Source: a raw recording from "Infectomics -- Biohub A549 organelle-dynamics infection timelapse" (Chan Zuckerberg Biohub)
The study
Live human lung adenocarcinoma cells (A549) carrying fluorescent reporters are filmed over time on Mantis, a combined label-free and light-sheet microscope, in three conditions: uninfected, dengue virus (MOI 5) and Zika virus (MOI 5). With this marker pair, 81 fields were filmed per condition, one well each.

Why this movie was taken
It is one of the Zika fields in a collection made to follow cell and organelle dynamics during infection; it was not chosen for what it shows and may be uneventful. Left panel: fluorescence, green = CAAX-mScarlet (plasma membrane), magenta = H2B-IFP (nucleus). Right panel: label-free phase of the same field, one plane. No channel reports which cells are infected. 11 frames, 120 min apart, from 5 h to 25 h after infection (taking the archive's 'hours post perturbation' as the first frame); 0.260 µm per pixel. Fluorescence is a projection that may not span the cells' whole depth, reduced in size and shown with gamma 0.7; the brightest parts can saturate. Contrast is fixed; bleaching, drift and focus are uncorrected. Fields of one well can overlap, so they are not independent replicates.

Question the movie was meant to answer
Do the shape, number, membrane and nuclei of the cells, and their appearance in phase, change between 5 and 25 h after Zika virus was added, and if so when and in which cells?

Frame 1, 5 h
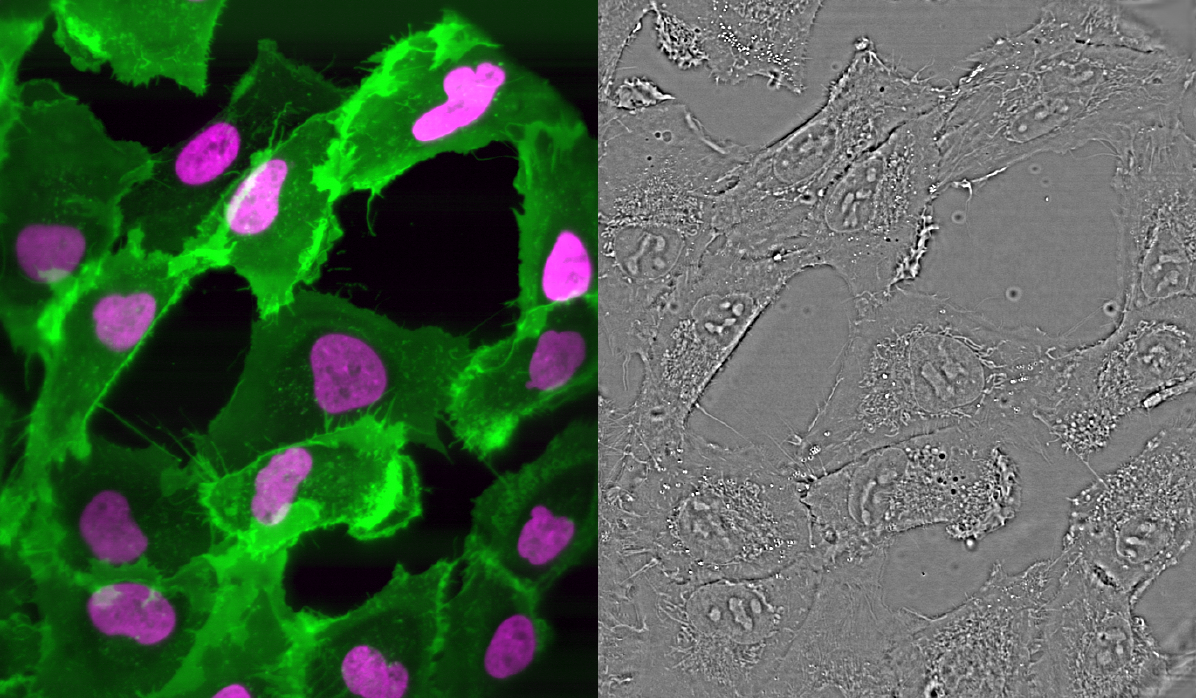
These A549 cells are lung epithelial tumour cells that spread, crawl and divide as a loose sheet. CAAX-mScarlet is anchored by its lipid tail mainly to the inner face of the plasma membrane, so it reports cell edges, ruffles and some internal membranes, while H2B-IFP marks chromatin. Phase adds nucleoli and cytoplasmic granules. From other work, Zika enters by endocytosis and copies its RNA on remodelled ER near the nucleus, with vacuoles, rounding and death usually coming much later. The experiment asks whether such changes appear by 25 h; since nothing marks infection, cell behaviour must serve as indirect evidence.

At 5 h the cells look healthy and motile. About fifteen nuclei, some cut by the field edge, are all in interphase, with smooth or lobed outlines, uncondensed chromatin and clear nucleoli in phase. The cells are flat and attached, touching neighbours but leaving bare gaps. Several push out ruffles, and fine filopodia or retraction fibres run into the gaps. The cell below the large central one has a thick ruffled margin and a few dark round bodies in phase, probably lipid droplets or vesicles. Small CAAX puncta in the central cell are probably endocytic or recycling membrane. None of this distinguishes infected from uninfected cells.

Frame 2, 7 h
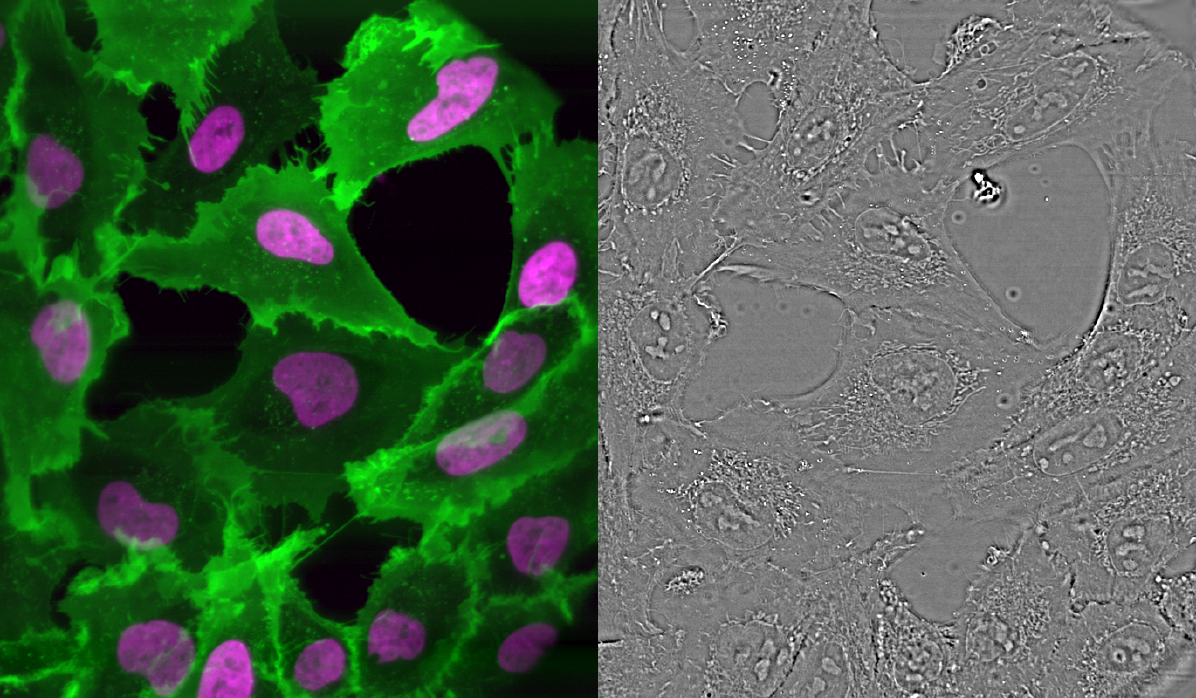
The cells are mainly crawling and respreading, partly closing the bare gaps, with no clear sign of injury. The cell above the large central one has lost its thick ruffled margin and flattened into a broad triangle that meets the central cell along a spiky border. Its edge on the remaining gap is now smooth and slightly concave, as expected where contractile actin tension outweighs protrusion. The ruffled cell below the central one has probably crawled about 50 µm toward its ruffled side, settling beside the right-hand neighbours, though the two-hour step leaves its identity inferred.

A cell at the lower edge has probably divided unseen. Where one cleft nucleus lay at 5 h, two small interphase nuclei of about 140 and 160 µm² now lie to either side of its place; immigration of one of them is possible but less likely. Cycling therefore seems to continue early, whatever the infection state.

The central nucleus has become indented beside its CAAX puncta, suggesting a juxtanuclear recycling or Golgi compartment pressing into it. Zika replication sites can indent nuclei in other work [PMC8699624], but other nuclei here were already lobed at 5 h. All nuclei remain in interphase with clear nucleoli.

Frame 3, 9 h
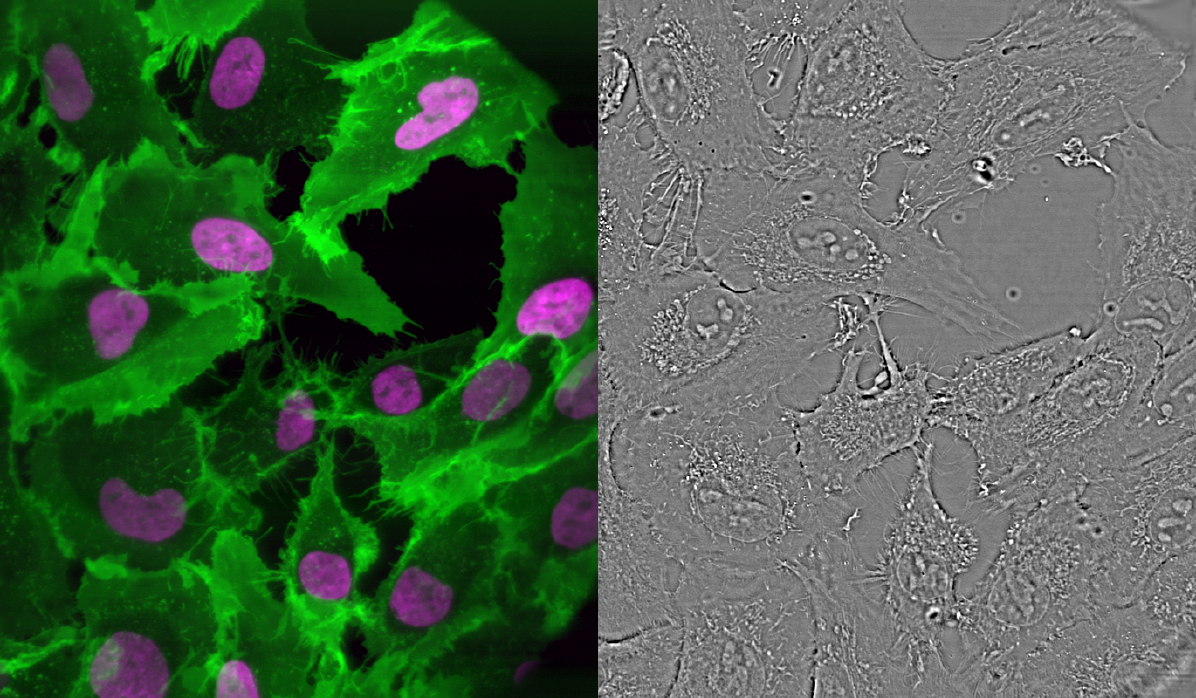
The large central cell has probably divided. Where its single large nucleus lay at 7 h, two compact, interphase-like nuclei of less than half its area now sit side by side, joined by tangled membrane, and the once broad cytoplasm is narrow and fringed with filopodia and retraction fibres. Mitosis itself fell between frames, so this is inferred from the nuclei. Two daughters respreading along fibres left by a rounded mother would fit the two-hour step, whereas injury-driven retraction would not explain the second nucleus. If so, the 7 h nucleus was probably in G2.

An earlier division has left a defect. The two small nuclei seen at the lower edge at 7 h have moved up and are linked by a faint H2B-positive thread roughly 12 µm long, which fits a chromatin bridge between sisters whose chromosomes did not fully separate. One of these cells has stretched a tapered process up toward the central daughters.

The left-hand cell has advanced a broad lamella across the former left gap, carrying its nucleus along. The lower-left nucleus has become a deeper crescent with CAAX puncta near its hollow, probably pressed by a juxtanuclear compartment, though viral ER remodelling cannot be excluded. No cell visibly dies.

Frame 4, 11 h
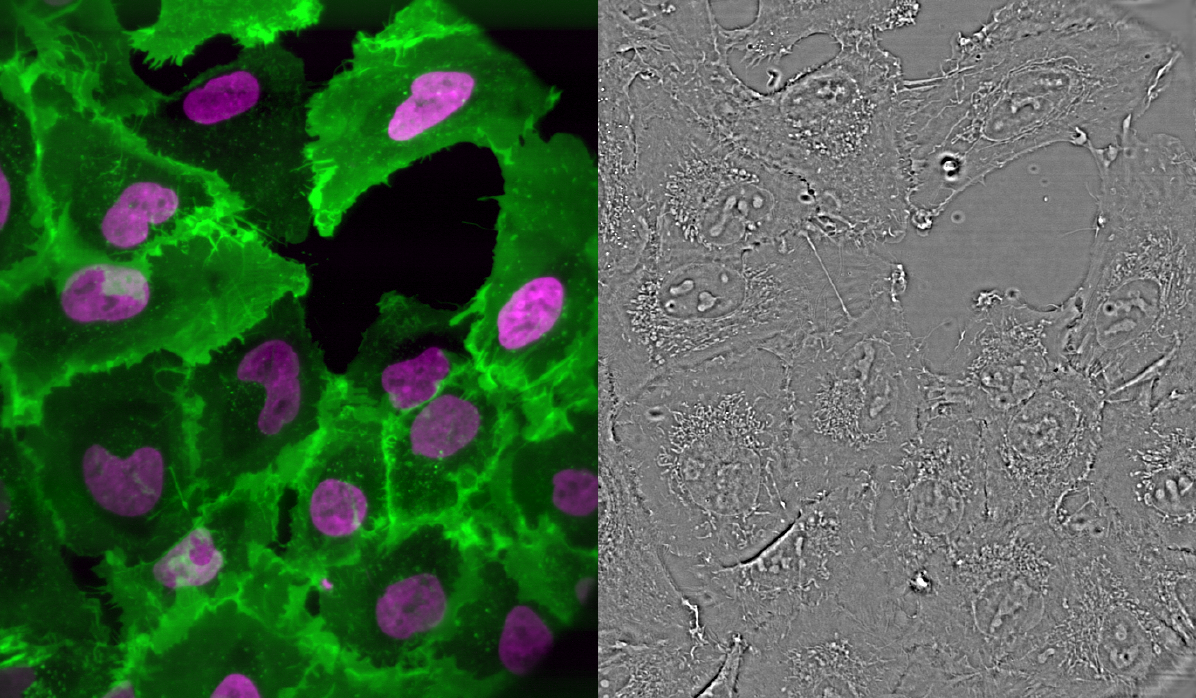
The probable daughters are finishing their respreading, which strengthens the case for division. The tangled filopodia and fibres between them at 9 h have largely gone, both cells have flattened into the sheet, and the right-hand one extends a thin lamella into the gap. Their nuclei have broadened and become indented, the left one into a crescent with CAAX puncta in its hollow. A regrowing juxtanuclear Golgi or recycling compartment could press in this way, so the shape is not specific to Zika.

Crawling cells trade ground. The triangular cell above has probably pulled its pointed lamella out of the central space, its nucleus retreating about 25 µm to the left, while the left-hand cell keeps the broad lamella it raised at 9 h and drives it farther toward the gap. The tapered cell has moved up and widened among the daughters, still tied to its sister by the H2B thread, which crawling has not broken.

CAAX now overlies part of two left-side nuclei, probably overlapping or folded membrane, although the projection cannot place its depth. A tiny H2B-positive body near a refractile particle may be debris. Phase shows granular cytoplasm but no obvious large vacuoles.

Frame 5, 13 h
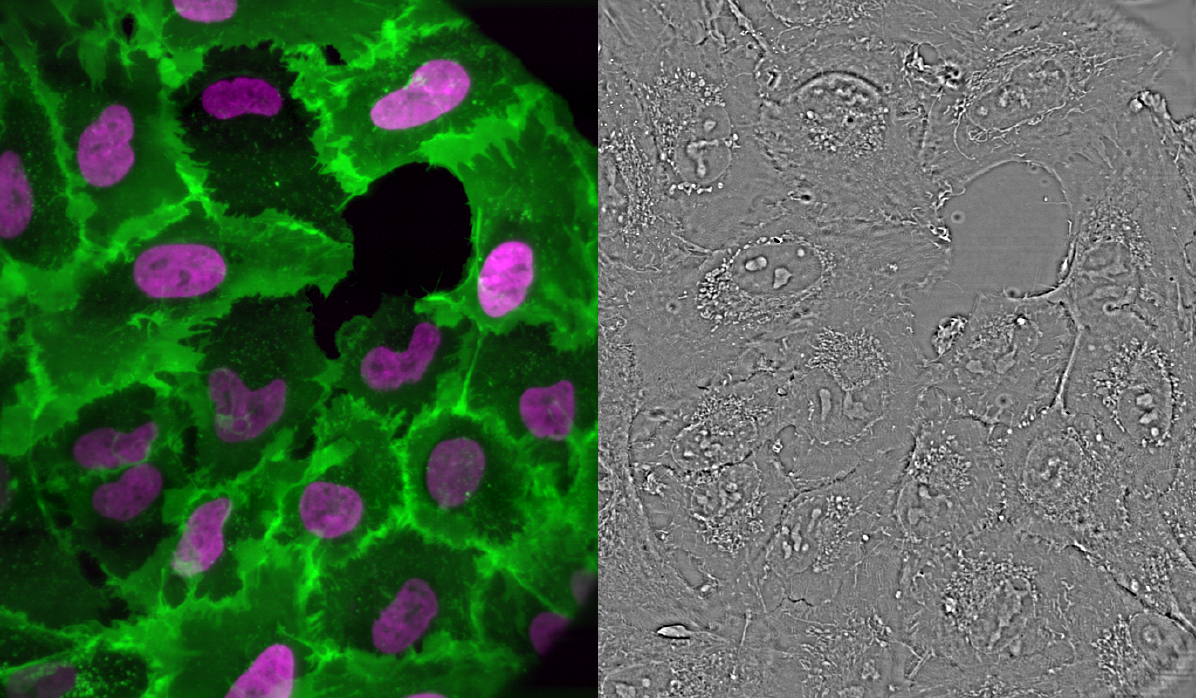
The sheet is closing up, and another cell has probably divided. Where the lower-left cell had one large crescent nucleus at 11 h, two smaller interphase-like nuclei now lie close together, each with granular cytoplasm in phase. Mitosis again fell between frames, and a neighbour's nucleus moving in is less likely but possible. Cell-cycle progression therefore probably continues in some cells, whatever their infection state.

Cells around the remaining gap have advanced, narrowing it and rounding much of its rim, as expected when crawling combines with edge tension. The upper right-hand cells overlap in a fringed lamella along the gap.

The two earlier daughters have V-shaped nuclei whose hollows now open toward the upper side; the left hollow holds CAAX puncta and clustered phase granules. This fits a repositioned centrosome–Golgi compartment pressing on the nucleus, though viral ER remodelling remains possible. CAAX has largely cleared from the upper of the two left-side nuclei, supporting transient overlap or folding. No cell visibly dies or fills with vacuoles.

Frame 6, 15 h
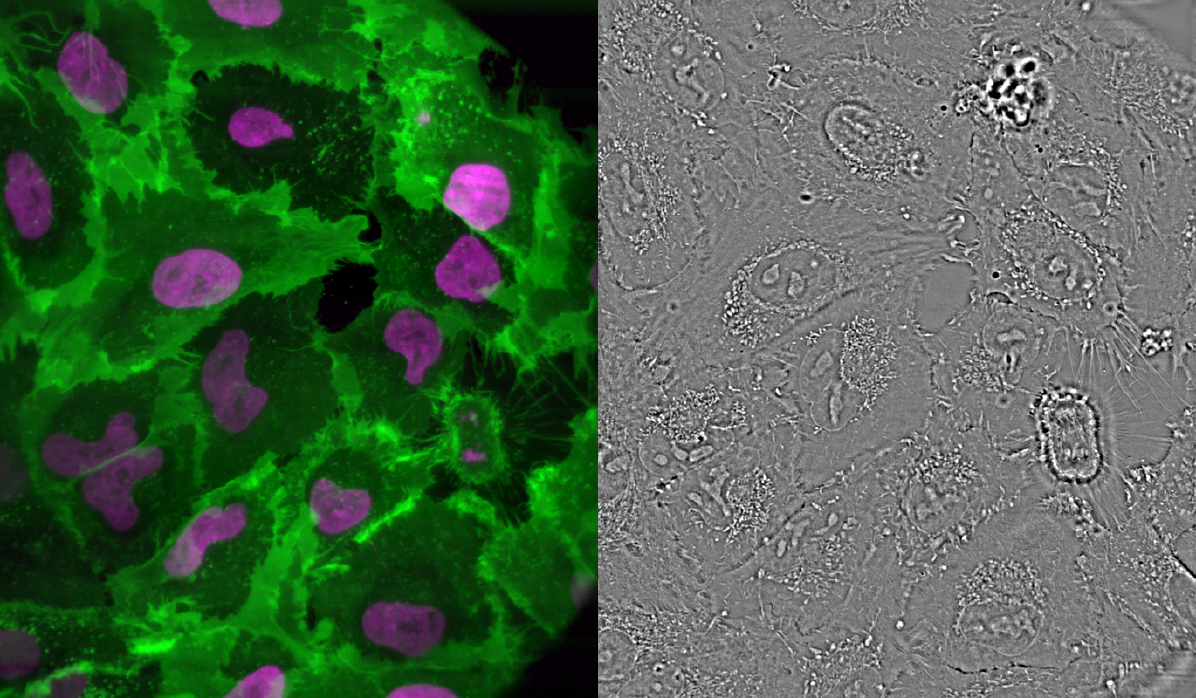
One cell is caught dividing, the first mitosis seen directly here. On the right, a rounded cell ringed by CAAX-positive protrusions holds two small, separated H2B masses in an elongated body, which fits late anaphase. The upper mass is fainter, perhaps lying at a different depth. Retraction fibres still tether the cell to its former footprint, where a smooth, oval nucleus lay at 13 h, so that cell probably rounded up. It has not arrested before anaphase, whatever its infection state.

Another cell has probably died, the first death in this field. Of the two brightest H2B nuclei at 13 h only one remains: the bilobed nucleus of the upper right-hand cell is gone, and in its place lies a refractile, bubbly body about 17 µm across with one small H2B spot. Its bright right-hand neighbour has moved about 20 µm toward it. Debris drifting in as that cell left the field would look similar, and no link to Zika is shown.

The neighbours have nearly sealed the gap, leaving two small openings. At lower left, a CAAX line now runs between the two touching nuclei, probably a boundary between daughters. The upper cell's nucleus has become smaller in outline and budded, with CAAX puncta nearby.

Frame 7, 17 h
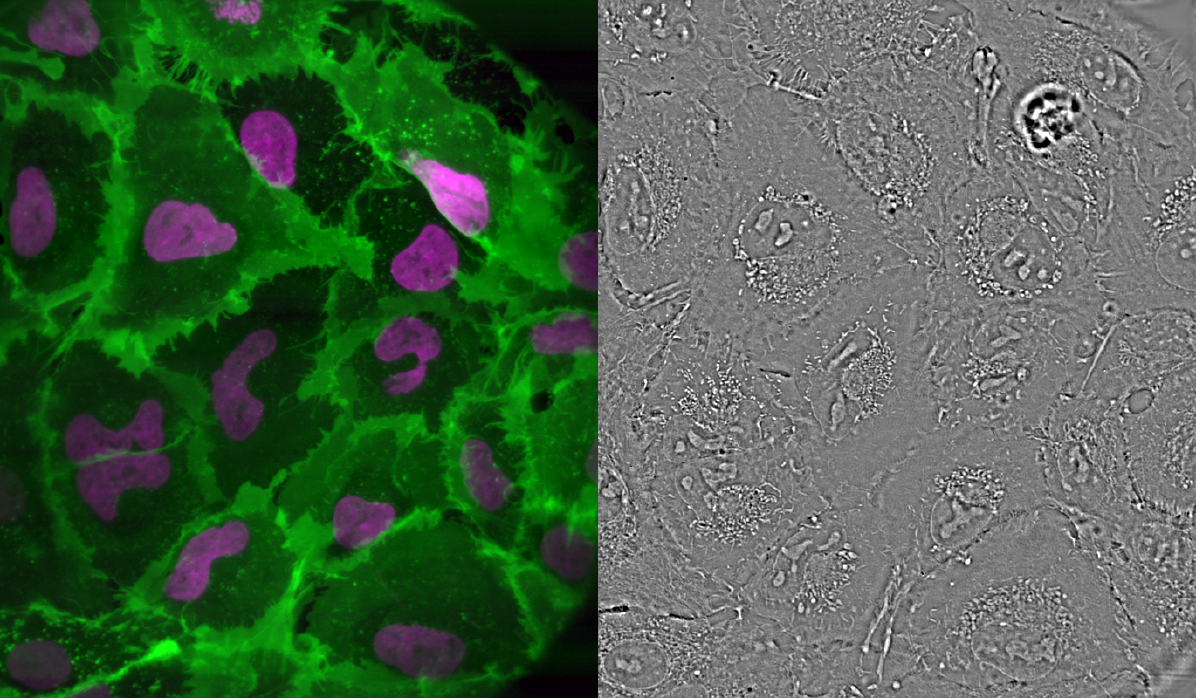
The cell caught dividing at 15 h has probably finished and its daughters have respread. The rounded body is gone, and two flat interphase-like nuclei of nearly equal area, about 160 µm², and similar H2B brightness now lie on the right, one near its site and one farther up. So this mitosis apparently completed, whatever the cell's infection state.

A second cell is entering mitosis at the upper field edge: its H2B has condensed into bright, separate threads, as in late prophase or prometaphase, though the edge cuts the nucleus. Crawling lamellae from the left- and right-hand neighbours have met and sealed the last openings of the central gap.

Nuclei keep deforming as cells shift. The upper cell's budded nucleus is a smooth oval again, so its smaller outline at 15 h was not lasting shrinkage. The brightest H2B nucleus has stretched into a wedge along a taut CAAX border, suggesting squeezing, and one daughter of the 9 h division has a hooked nucleus with a narrow neck. Neither is specific to Zika.

The refractile body has become compact and round and moved about 12 µm. It now lacks a clear H2B spot, as a detached corpse losing its chromatin would. Phase shows no widespread large vacuoles.

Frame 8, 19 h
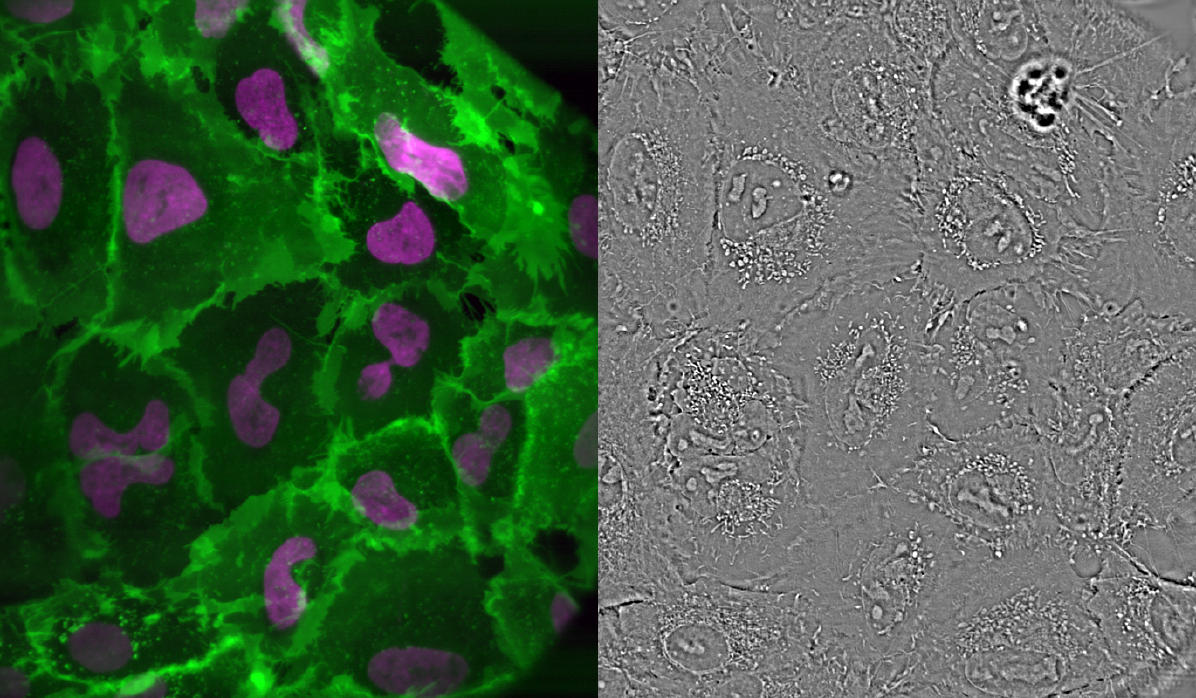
The sheet stays largely closed and alive, but its cells keep pulling on one another and their nuclei keep deforming. The hooked nucleus of 17 h has opened out into two unequal lobes joined by a thin H2B-positive neck. Because this grew from an already narrow neck, without rounding or chromatin condensation, it looks like nuclear constriction rather than mitosis. The neighbouring crescent, its probable sister from the 9 h division, is waisted too, as is one daughter of the 15 h mitosis. Constriction thus falls on cells that have recently divided. Cytoskeletal tension, a weak lamina or a large juxtanuclear compartment could produce it; no label links it to Zika.

The cell condensing its chromosomes at the upper edge has probably divided, since two interphase-like nuclei now lie there, one drawn out along a bright CAAX border.

Adhesion remains dynamic: a small opening has appeared to the right, bridged by thin CAAX strands, as expected when neighbours pull apart and leave retraction fibres.

In the lower-left pair, the CAAX line between the nuclei is broader but unbroken, still consistent with a daughter boundary. The upper cell has coarser, denser perinuclear granules in phase, perhaps vesicles or lipid droplets. No cell visibly dies.

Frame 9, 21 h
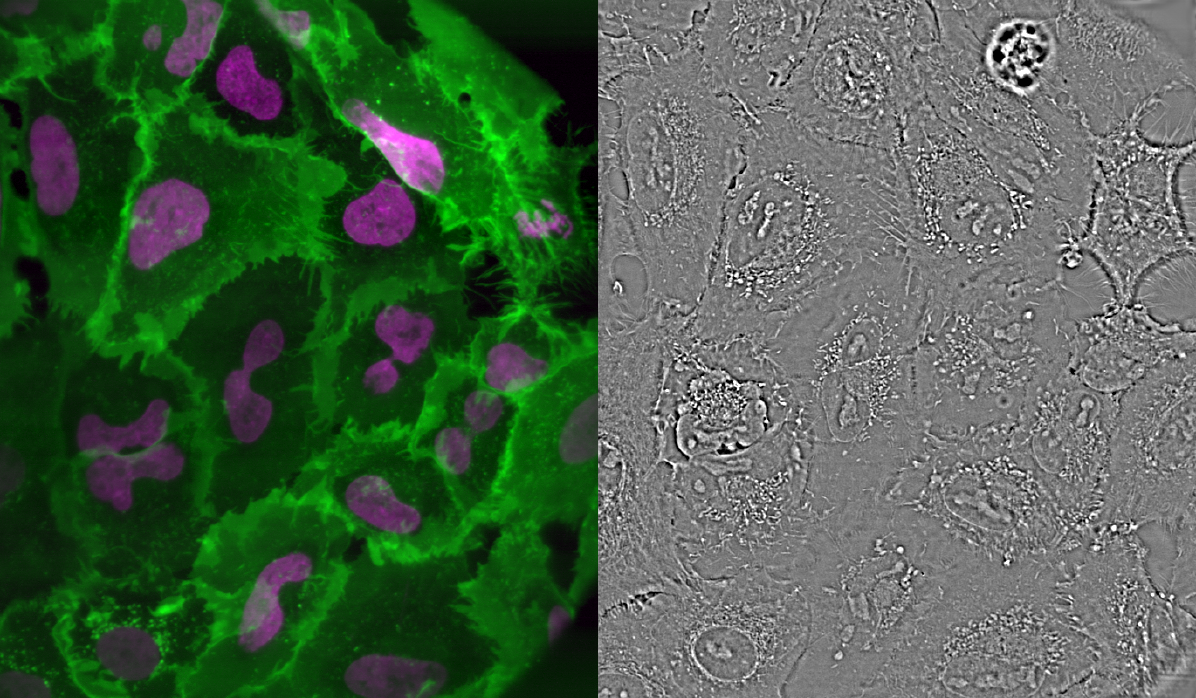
A cell on the right is in mitosis. Its nucleus, smooth and cut by the field edge at 19 h, has condensed into separate bright H2B threads with about twice the mean brightness, as in prometaphase. The cell has pulled in to a star-shaped body with concave edges, leaving retraction fibres across widened openings, so mitotic retraction explains much of the loosening here. It is not yet fully round. New openings at the left edge show that cells part elsewhere too.

Nuclear constriction persists: the hooked nucleus keeps its thin neck, its crescent sister has a tighter waist, and the waisted daughter of the 15 h mitosis now appears as two bodies without condensation. The brightest nucleus is drawn out further along its taut border. Beside one of the new upper-edge nuclei lies a separate round H2B body about 6 µm across. It could be a micronucleus left by that recent division, which would imply a missegregated chromosome, or a lobe joined out of view.

In the lower-left pair, the CAAX line is sharp. The upper cell's nuclear rim has become thick and contrasted in phase, with a dark cleft along it, suggesting that the cell is contracting and thickening rather than clearly vacuolating. The refractile body still lacks H2B.

